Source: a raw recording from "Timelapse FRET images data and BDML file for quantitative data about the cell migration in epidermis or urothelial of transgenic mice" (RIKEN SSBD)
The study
The authors use intravital two-photon imaging of anaesthetised adult mice expressing the ERK FRET sensor EKAREV to compare cell movement in ear epidermis and bladder urothelium. Across the collection, tissue is unwounded, needle-wounded (skin) or laser-ablated (bladder), and some wounded mice received the MEK inhibitor PD0325901.

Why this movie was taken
It is one recording of unwounded bladder urothelium, apparently used to track nuclei. No wound or drug is recorded. The sensor is the nuclear form, EKAREV-NLS. Grey is the CFP channel alone, excited at 840 nm; it is not a ratio, so brightness does not report ERK activity. There is one panel of 394 x 430 pixels at 0.71 µm/pixel (about 280 x 305 µm), with 61 frames about 6 min apart, from 0 to 362 min; true times differ from even spacing by up to 3 min. Each frame is one optical plane, apparently chosen from a z-stack, so the layer in view and the brightness can change for optical reasons. Rigid alignment and cropping removed large field jumps and also any uniform motion of the sheet. Light smoothing, fixed contrast and gamma 0.6 were applied.

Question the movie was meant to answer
Do nuclei in unwounded urothelium change position over about 6 h, and if so how far, in what directions, and how does this compare between neighbours and regions?

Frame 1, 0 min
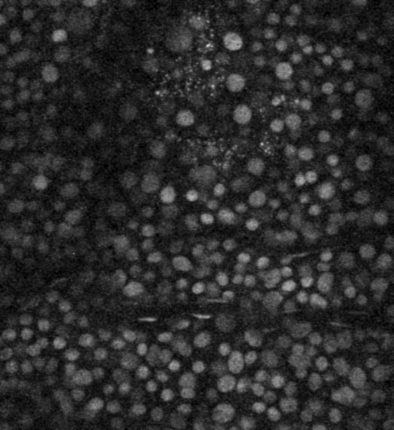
The urothelium is a thin, stratified barrier: small basal cells sit on the lamina propria, intermediate cells lie above them, and very large umbrella cells, often polyploid or binucleate in mice, seal the surface against urine. In adults it normally turns over very slowly, yet it can regenerate quickly after injury, and its cells slide and reshape as the bladder fills. EKAREV-NLS confines the sensor to nuclei, so here its CFP marks where each cell is. The recording asks how far cells shift when no wound calls them to migrate, a baseline for the laser-ablated bladders.

At the start the sheet looks intact and densely populated, with no gap or common nuclear orientation to suggest directed movement. Nuclei range from about 7 µm to 13 µm or more across, so this single plane probably cuts obliquely through several layers: the small, crowded ones are likely basal, and the large, round, well-spaced ones intermediate or umbrella cells. Fine bright granules cluster around a few large, dim nuclei, perhaps autofluorescent lysosomes in umbrella cells. In the lower half, thin, flattened nuclei lie along a dark band, probably stromal, muscle or vessel cells where a fold brings underlying tissue into the plane. Whether any cell is moving cannot be judged yet.

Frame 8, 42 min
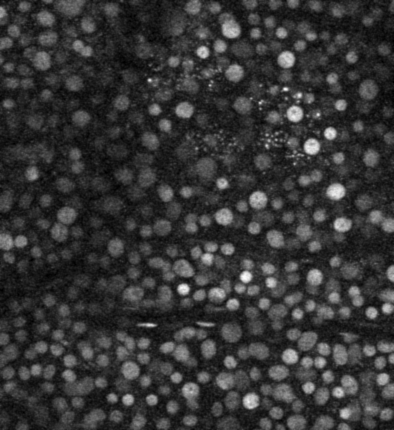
The urothelium is stretching as a sheet. Tracked nuclei move outward from the middle of the field: in the upper half they shift about 6 to 9 µm toward the upper edge, the lower large nuclei and the flattened ones beside the dark band shift about 4 to 9 µm the opposite way, and the side nuclei drift outward too. Central nuclei barely move. Spacing grows by roughly 8% along one axis and 4% across it, building gradually over 42 min while recognisable neighbours keep their arrangement. Cells crawling independently would reshuffle, so the wall is probably being passively stretched, perhaps by urine filling the anaesthetised bladder, with folds flattening; relaxing tension in the mounted tissue could do the same.

Alignment hides any shared translation, but not this spreading. The granules fade at 24 min and return by 30, and the flattened cells near the upper dark seam give way to round nuclei, so a changing depth of view explains most nuclei that appear, vanish or brighten. No division is evident.

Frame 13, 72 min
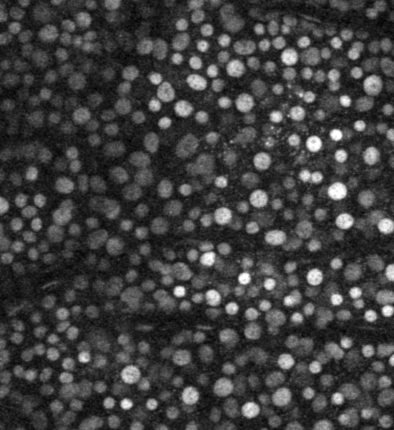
The urothelium keeps stretching, but more slowly and mostly along one axis. Nuclei near the upper edge move another 2 to 5 µm outward and those near the lower edge 3 to 6 µm the opposite way, adding roughly 2 to 3% along that axis and about 1% across it. Two slender nuclei in the lower fold, probably in the lamina propria, sat about 39 µm apart at the start and about 42 µm apart by 66 min, so the tissue under the epithelium has stretched too. This fits continued bladder filling or unfolding, with the wall perhaps stiffening or the filling slowing.

Not all motion is shared: in the upper right, a small nucleus shifts gradually by about 4 µm relative to its large, bright neighbour, more than uniform stretch predicts. Cell layers may be shearing, or that cell may be moving by itself.

The crowd of small and oval nuclei in the upper half probably reflects deeper sampling, not proliferation. The granules peak at 48 min, nearly vanish by 66 as flattened nuclei line the seams, then partly return at 72, supporting their superficial position and the seams as folds exposing underlying tissue. No division is evident.

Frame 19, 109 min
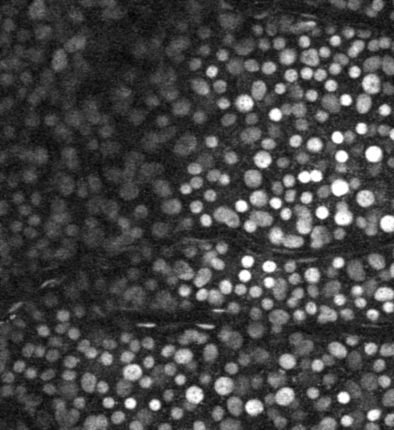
The sheet has stopped stretching, while cells now shift locally against one another. Large nuclei near opposite edges keep their spacing to within about 1%, so filling or unfolding has probably stalled, or the wall has reached a mechanical balance.

In the upper right, a small bright nucleus and a large bright one gradually approach each other by about 3 to 4 µm, while a close pair nearby stays nearly fixed. Near the lower edge, two similar small nuclei separate by about 3 µm. These slow, local shifts weaken uniform stretch as the whole explanation. Layers sliding over one another is likely where nuclei differ in size; crawling or local strain could also contribute. By contrast, the cells below the folds slide sideways together by about 2 to 3 µm while those above shift slightly the other way. That is a skew shared by the whole field, through tissue shear or drift during the scan, and not rearrangement.

Granules peak again at 78 and 103 min, then largely vanish as crowded small nuclei and flattened seam nuclei sharpen, so the plane has moved toward the basal side. The dimming upper left probably reflects tilt or depth, not cell loss. No division is evident.

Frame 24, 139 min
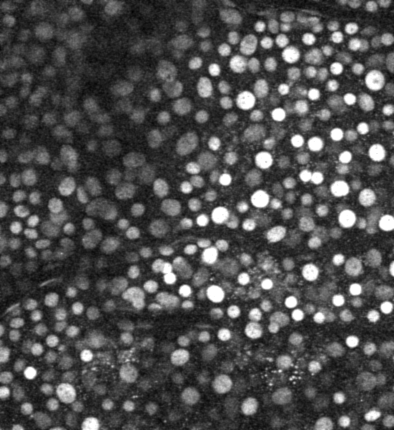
The urothelium has largely stopped expanding, but its cells keep shifting locally, and the whole field ends slightly skewed. Most tracked nuclei above the seams drift about 1 to 3 µm toward the right edge, and most below drift 1 to 3 µm the opposite way, while some central ones barely move. Spacing between the upper and lower nuclei grows by only about 1%. The skew swings back and forth between frames, grows smoothly across the field without a step at the folds, and has no matching rise or fall at the sides, so slow tissue drift while each frame was scanned line by line is at least as likely as real shear. In the upper right, two small, similar nuclei separate by about 3 µm, mostly by 127 min; they are too close together for that skew to separate them, so local rearrangement or strain within one layer is plausible.

Large, bright nuclei between the seams emerge by 121 min, give way to flattened seam nuclei at 133, then return with the granules at 139. They are probably resident superficial or intermediate cells re-entering the plane, not arrivals. Nuclei reappear in the dim left region too, supporting the view that no cells were lost. No division is evident.

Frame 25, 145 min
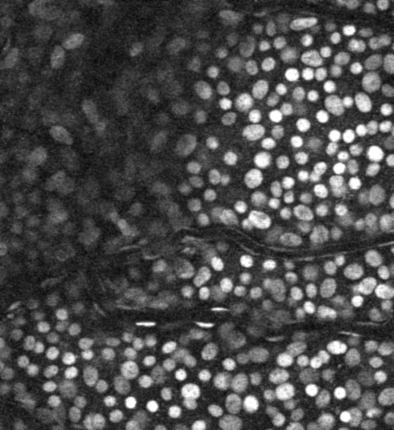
The urothelium shows little real rearrangement in these 6 minutes, but the plane has moved abruptly toward its basal side and exposes how the wall is built. Granules and many large, bright nuclei vanish together, replaced by crowded, mostly smaller nuclei, probably basal and intermediate cells. Along the folds, slender nuclei about 14 µm long and fine, wavy paired lines appear. These are probably fibroblasts, or the endothelium of capillaries that in the bladder run just beneath the epithelium. In the dim left region, sparse oval nuclei suggest that the plane has partly left the epithelium for stroma, though light loss with depth could contribute.

Large nuclei still recognisable in the upper right stay within about 1 to 2 µm, so the sheet has not reshuffled. Several near the lower edge appear 2 to 3 µm closer to the folds, but cutting a tilted layer deeper could produce that. So many cells swapping within one interval argues against migration, loss or proliferation, and no division is evident.

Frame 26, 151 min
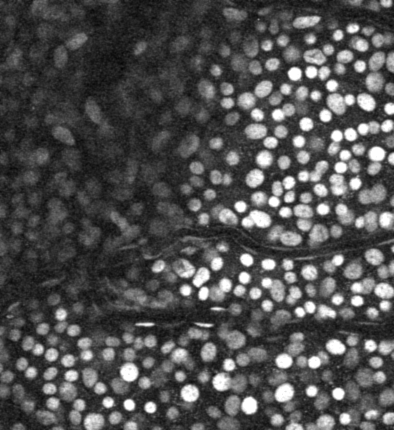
The urothelium keeps its neighbourhoods intact while the field skews as a whole. Nuclei near the upper edge slide about 2 µm to the right, those just above the folds less than 1 µm, those between the folds barely at all, and those below up to 1 µm the opposite way. Sparse oval nuclei in the dim left region, probably stromal, shift with the upper epithelium, so epithelial cells are not crawling over a fixed base. The shift grows evenly across the field and passes through the folds without a step, and the sides neither rise nor sink as rotation would require. Drift of the tissue during line scanning would produce just this, so strain through the wall, from folds settling or muscle tone, cannot be read from one frame.

Large nuclei near the lower edge brighten again and move about 1 to 2 µm away from the folds, largely reversing their apparent approach at 145 min. This supports cutting a tilted layer at a changing depth, or scanning drift, and not migration. In the upper right, small and large neighbours keep their arrangement, and no division is evident.

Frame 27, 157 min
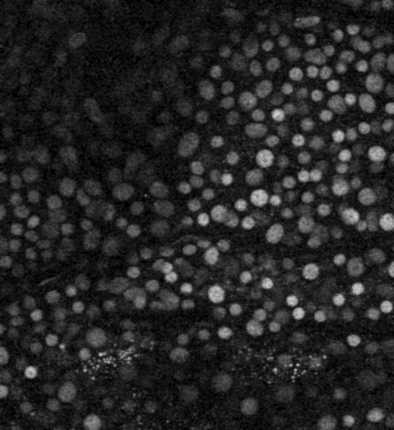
The urothelium held its arrangement over these 6 minutes, and the optical plane swung back toward the lumen. Nuclei recognisable in both frames, above, between and below the folds, mostly stay within about 1 µm, so the skew seen at 151 min has paused.

The slender nuclei and wavy lines along the folds nearly vanish, and round epithelial nuclei now span much of those seams. This supports the folds being ridges of lamina propria that the epithelium covers, rather than gaps in it. On the dim left, crowded small nuclei sharpen while the stromal ovals fade, confirming that epithelium persists there.

Below the folds, granules return in two patches about 40 µm wide. One surrounds a pair of large, dim nuclei about 20 µm apart, probably a binucleate umbrella cell with its lysosomes, though membranes are unlabelled. The whole field, background included, drops to about half its brightness in this one step, so a change in excitation or detection, and not the plane or a loss of cells or sensor, explains most of the dimming. No division is evident.

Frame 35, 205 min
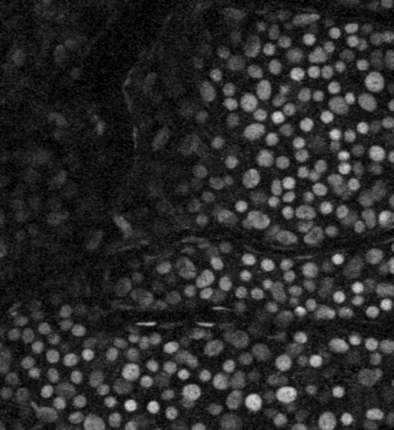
The urothelium ends these 48 min almost where it began, but one unusual cell travels through it. Near the lower left margin, a small, bright body appears at the edge of the field by 163 to 169 min and changes form in every frame: C-shaped, then forked, then hooked by 193 min, and a thin tip by 205. It moves roughly 20 µm in about 30 to 36 min past epithelial nuclei that hardly shift. Such speed and squeezing suggest a migrating leukocyte with a deformable nucleus, though autofluorescent contents cannot be excluded.

Urothelial nuclei recognisable at both ends, above, between and below the folds, mostly stay within about 1 to 2 µm, so passive forces are probably near balance and the urothelial cells themselves show no sustained migration.

The abrupt change between 175 and 181 min is anatomical. Below the folds, granules and sparse, large, dim nuclei give way to crowded, mostly smaller ones, as expected beneath umbrella cells. Slender nuclei about 14 µm long lie parallel to the lower seam, supporting a lamina propria ridge. On the left, epithelium yields to sparse stromal nuclei and, by 205 min, a dark channel about 25 µm wide, bordered by a thin, kinked line and a slender nucleus on each side. It is probably a small vessel, wider than a capillary. No division is evident.

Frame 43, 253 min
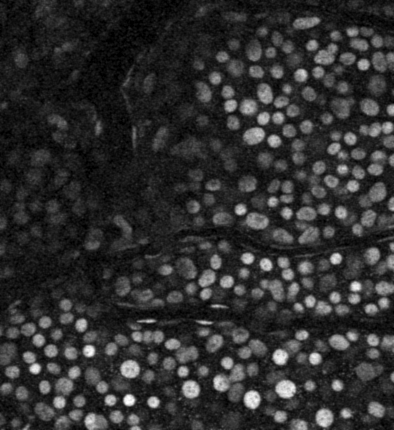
The urothelium now eases back slightly along the axis it had stretched: over 48 min, many nuclei in the upper half move 2 to 3 µm toward the folds, and those below move about 2 to 4 µm toward them from the other side. Spacing across the field shrinks by roughly 2 to 3%, unevenly, so the balance noted at 205 min was not final. Falling bladder pressure, muscle tone or deepening folds could cause this; because the layers are tilted and depth keeps changing, part may be apparent.

In the upper right, two similar small nuclei gradually approach by about 2 µm, mostly after 211 min, suggesting local strain or rearrangement within a layer. The shape-changing body near the lower left margin is a smooth, bent ribbon at least 18 µm long at 211 min, thin at its middle and swollen at its tip. It is hard to find in the deeper planes at 217 to 229, and a short process is back beside the same nuclei at 235 and 247. A leukocyte nucleus drawn out between epithelial cells would look like this.

The granules and large, dim nuclei below the folds return at 211 and 235 min, alternating with crowded smaller nuclei, so the sampled layer changes rather than the population. Slender fold nuclei and the kinked line persist, supporting a stable subepithelial structure. No division is evident.

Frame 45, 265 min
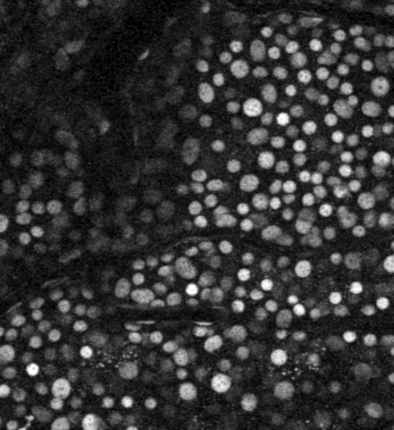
The urothelium keeps its neighbours in order while the field skews again. Large and small nuclei alike slide about 2 to 3 µm to the right in much of the upper epithelium, those between the folds mostly stay put, and those below move about 1 to 2.5 µm the opposite way. Most of this happens by 259 min. The left and right sides do not move in opposite directions as rotation would require, and the shift changes smoothly through the folds instead of stepping at them. The still zone therefore need not be a mechanical hinge: it is where alignment holds the field, and drift during scanning is the simpler cause. The earlier shortening has stopped: spacing across the field ends within about 1% of its value at 253 min.

The plane moves lumenward. Large, round nuclei with dark internal spots, probably nucleoli or dense chromatin, sharpen in the upper right, and granules return around large, dim nuclei below the folds. Round nuclei now cover part of the upper seam, and crowded small ones reappear on the left by 265 min, indicating resident cells resampled, not arrivals. Near the lower left margin, the bright, shape-changing body is club-like at 259 min and lobed at 265. Slender nuclei at the lower fold persist. No division is evident.

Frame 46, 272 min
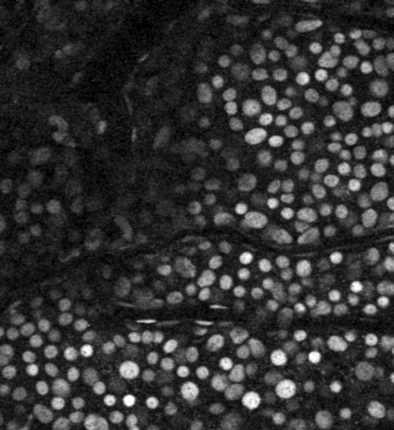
The urothelium keeps neighbours in order as the last skew partly reverses and the sheet shortens by about 1%. Many upper nuclei ease back up to about 1.5 µm left, and many below the folds move 1 to 2 µm right; nuclei between the folds barely shift. Those near the upper edge also move 1 to 3 µm toward the folds, and some lower ones up to 2 µm toward them. Reversal within one interval argues against crawling. It fits drift during scanning best, with elastic wall movement or a deeper cut through tilted layers as other possibilities.

The plane drops basally: granules vanish, smaller nuclei crowd below the folds, and the kinked line sharpens. Slender nuclei now line both sides of the lower seam, about 10 µm apart, as expected for a thin lamina propria core or vessel walls. Two large nuclei that were dim beside the granules become sharp here. They therefore sit beneath the granules. They could belong to intermediate cells, or to the same umbrella cells, whose internalised apical membrane is delivered to lysosomes [PMC5993304] that may lie above the nucleus. No division is evident.

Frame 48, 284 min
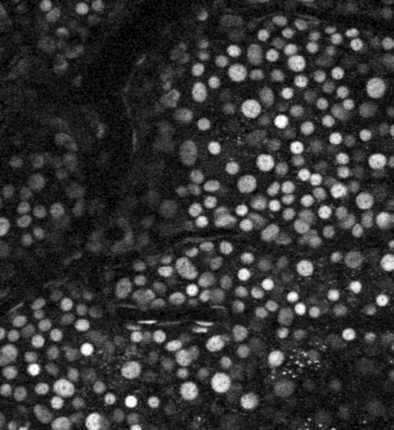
The urothelium appears to shorten briefly and then recover, ending close to where it started. By 278 min, many upper nuclei have moved about 2 to 3 µm toward the folds and several lower ones about 1 µm toward them from the other side; by 284 min both have largely returned, with neighbours still in order. The approach accompanies a deeper cut and the return a lumenward one. A single-frame excursion like this is explained better by drift during scanning or by sampling tilted layers than by crawling, and wall flexing is possible. A few nuclei at the left edge of the upper epithelium stay displaced about 3 µm, probably local strain.

The lumenward plane separates the layers: round nuclei with dark internal spots sharpen in the upper epithelium while many oval ones fade, so those ovals lie deeper. Below the folds, granules return in a patch about 40 µm wide beside a large nucleus that was sharp at 272 min and is now dim, supporting its position beneath them. Two bright, touching small nuclei in the upper right were already separate but faint at 272 min, so they are not new daughters.

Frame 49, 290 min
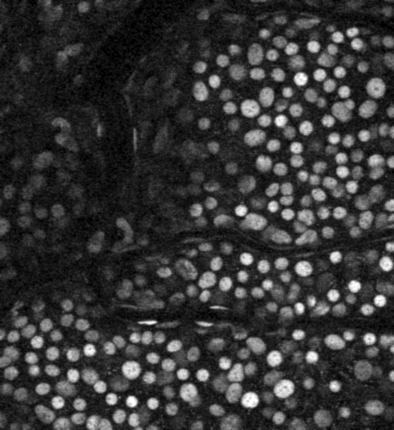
The urothelium held its arrangement over these 6 minutes: nuclei recognisable in both frames, above, between and below the folds, mostly stay within about 1 µm. With the displacement of 278 min gone, nothing here shows the cells migrating.

The plane has dropped basally again. Below the folds, the granules vanish and the large nucleus beside them becomes sharp in the same place, further evidence that it lies beneath them. Nearby, another large, round nucleus fades and smaller ones replace it, while large neighbours on either side stay bright. Large nuclei thus occupy more than one depth, so size alone cannot assign a layer, as I suggested at 0 min.

Wavy paired lines return at the upper fold, bordered by elongated nuclei up to about 18 µm long, perhaps cells flattened against the lamina propria. On the left, strongly curved nuclei sharpen, possibly endothelium or pericytes wrapping small vessels. No division is evident.

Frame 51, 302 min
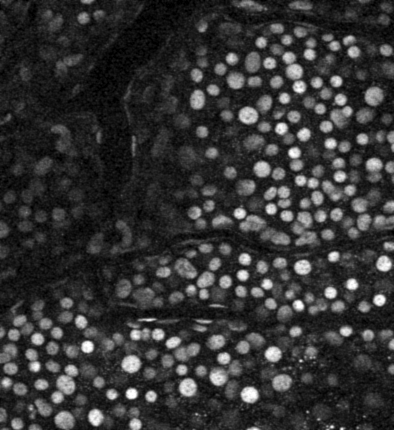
The urothelium shortens by about 4 to 5% along the axis it had stretched, with almost no change across it, and neighbours keep their order. Nuclei near the upper edge move about 5 to 8 µm toward the folds, mostly after 296 min; those below approach more evenly, by about 3 to 5 µm, and those between barely move. Lengthwise spacing is now close to its value at 0 min. Left-side stromal nuclei and the kinked line shift with the upper epithelium, so cells are not crawling over the lamina propria. The whole wall may be relaxing through muscle tone or falling bladder pressure, but drift during line scanning would also carry all layers together and change only one axis, so part of this step is probably apparent. At 278 min shortening came with a deeper cut; now it comes with a lumenward one, which weakens depth as the common cause.

The plane also seems to tilt. At 296 min deeper ovals sharpen above while granules return below, then round superficial nuclei sharpen above as curved stromal nuclei return on the left. Near the lower left margin, the bright, shape-changing body is a compact C at 296 min, about 8 to 10 µm long, and two spots by 302. It could be the lobed nucleus of a leukocyte or a fragmenting, dying cell; nothing marks it as mitosis.

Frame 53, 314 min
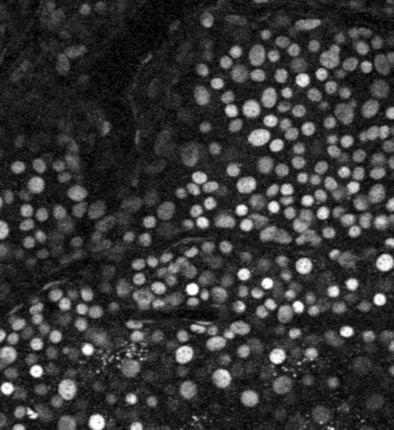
The urothelium regains about 3% along the axis that shortened by 302 min, with its neighbours still in order. Nuclei near the upper edge move 4 to 5 µm away from the folds and those below about 1 to 3 µm the other way, while those between barely move. A skew accompanies it: by 308 min the upper cells slide right by 4 to 5 µm and many lower ones left by about 1 to 3 µm; by 314 the lower cells have returned and the upper ones have partly done so. Stromal structures on the left follow the upper epithelium, which argues against migration over the stroma. Length and skew now reverse from frame to frame, and both change only across the scan lines, so drift during scanning probably contributes most, with elastic flexing of the wall possible.

At 314 min crowded round nuclei sharpen on the left. Many were faintly present at 302, so they are residents resampled lumenward. A large nucleus below the folds dims as granules appear around it, again placing it beneath them.

The jagged body at lower left stays beside the same nuclei but changes outline in each frame, zigzag at 308 min and folded at 314, without producing daughters. Inert debris should not reshape like this, so a paused leukocyte or a dying cell is more likely.

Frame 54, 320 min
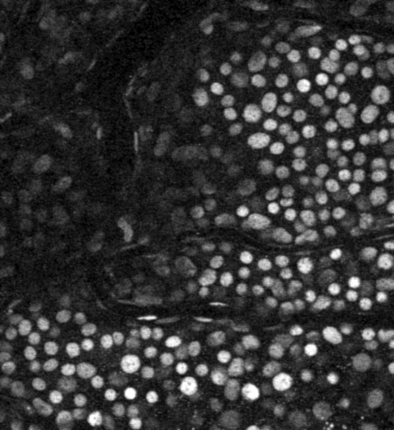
The urothelium shortens again, by about 3%, undoing the change seen at 314 min with its neighbours still in order. Nuclei in much of the upper epithelium move 2 to 5 µm toward the folds, those below approach by 2 to 4 µm, and those just above and between barely move. Repeated reversals argue against migration. They could be flexing of the wall, but drift during scanning and a deeper cut through tilted layers explain them as well.

That deeper cut exposes the base of the folds. Crowded epithelial nuclei on the left yield to sparse stromal ones, while the strip between the seams narrows to a faint rounded end bordered by thin lines, so it is probably an epithelial furrow with lamina propria wrapping its tip. Slender nuclei about 14 µm long sharpen along the lower fold, like fibroblasts or endothelium. Granules above the large nucleus vanish as it brightens, again placing it beneath them. The jagged body shrinks to a faint spot, so most of it now lies above the plane, within the epithelium. No division is evident.

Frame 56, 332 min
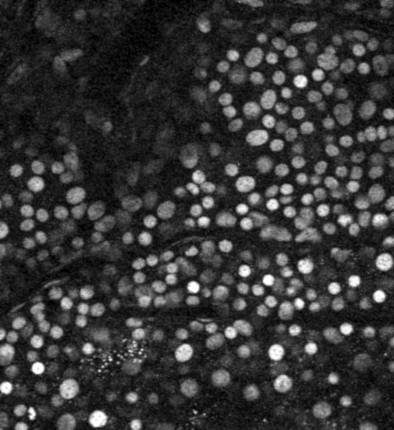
The urothelium lengthens again slightly, by about 2%, so much of the shortening seen at 320 min was another reversal. By 326 min many upper nuclei slide about 2 µm right. By 332 they have swung back past their starting point, ending about 2 to 3 µm left and, near the upper edge, 2 to 3 µm farther from the folds. Those between the folds barely shift, and lower ones move 0 to 2.5 µm away. Neighbours stay in order, so crawling is not needed; the sideways swing within 6 min points to drift during scanning more than to elastic movement of the wall.

After 326 min the plane jumps lumenward, and round epithelial nuclei cover the stroma on the left. The lower seam fades toward the left, where the furrow's nuclei nearly meet the epithelium below, so this lamina propria ridge probably sinks beneath a continuous epithelial cover. Granules return over the large nucleus as it dims. The jagged body reappears in the same spot, again with a new outline, which places it in the epithelium and fits a leukocyte or dying cell better than mitosis. No division is evident.

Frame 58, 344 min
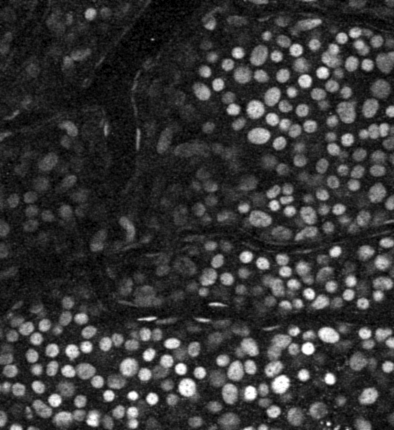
The urothelium keeps its order while the field skews again, mostly by 338 min, then holds. The farthest upper nuclei slide about 3 to 4 µm right and 1 to 2 µm outward, while those nearer the folds move only about 1 µm. Nuclei between the folds stay put, and large ones below shift about 2 µm left. This graded displacement is shared by stromal nuclei on the left, so the epithelium is not crawling over its base. Its smooth growth with distance, with no step at the folds, is what drift during scanning gives, though wall strain could add to it; length changes by less than about 1%.

The plane first seems to tilt. At 338 min the left cuts deeper, sharpening the kinked line, while at lower right new granules appear as a nearby large nucleus dims, again placing such nuclei beneath them. By 344 min most of the field is deep. Small nuclei crowd below the folds, the furrow's left end fades, and slender nuclei about 14 µm long line both sides of the lower ridge, about 10 µm apart, like endothelium or fibroblasts. Similar slender nuclei flank the kinked line and the opposite side of the dark channel it borders, supporting a small vessel. No division is evident.

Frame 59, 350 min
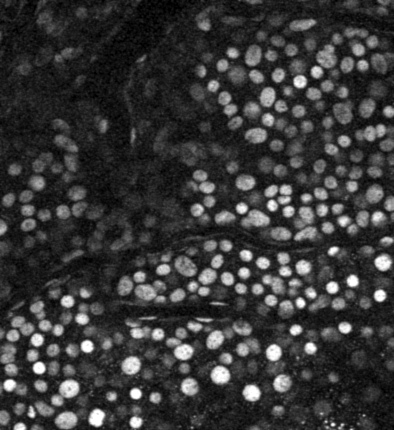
The urothelium keeps its neighbours in order as the last skew reverses. The farthest upper nuclei return about 3 to 5 µm left, those nearer the folds only 1 to 2 µm, those in the furrow barely move, and those below shift about 1 to 2 µm right. The kinked line follows the upper epithelium. This graded reversal, with little change in length, argues against crawling and fits drift during scanning at least as well as elastic wall strain.

A lumenward plane shows the stratification. Below the folds, several small, bright nuclei fade while large, round ones about 13 µm across sharpen where they were faint, so these lie above small neighbours. At lower right, large nuclei dim among granules, lying deeper than that layer. Round nuclei fill the furrow's left end and crowd both flanks of the lower ridge, whose slender nuclei stay put, supporting a thin lamina propria core. Many were already faintly present, so they are residents. No division is evident.

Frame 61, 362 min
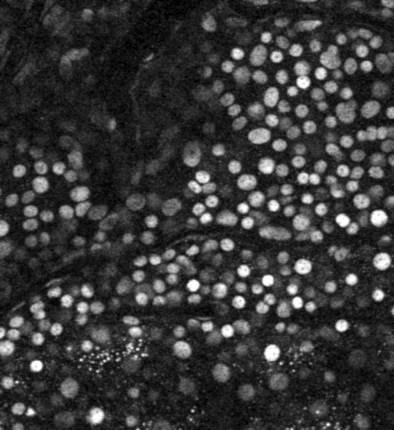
The urothelium keeps its neighbours in order through one more shared shift. By 356 min, many upper nuclei have moved about 1 to 2 µm toward the folds and lower ones approach by a similar amount. By 362 min the upper ones have returned but slid about 2 to 4 µm right, and several below have shifted 1 to 3 µm left, while those in the furrow barely move. The kinked line moves with the upper tissue, so crawling over the stroma is unlikely; scanning drift explains the swing at least as well as wall strain. Beneath these swings, the sheet has given back most of its early lengthwise stretch: spacing ends only about 1 to 3% above its value at 0 min.

The plane moves lumenward by 356 min and stays there. Round and oval nuclei now bridge much of the gap between the left and upper epithelium, supporting a continuous cover over the stroma. Granules return as large nuclei below the folds dim beneath them. In the furrow, large oval nuclei yield to smaller round ones, reaffirming that size does not assign layer.

The recording ends without evident division or sustained directed migration of urothelial cells. They still drift slowly past one another, by about 3 µm over any 3 h, while the bright, shape-changing body at lower left stays where it settled.

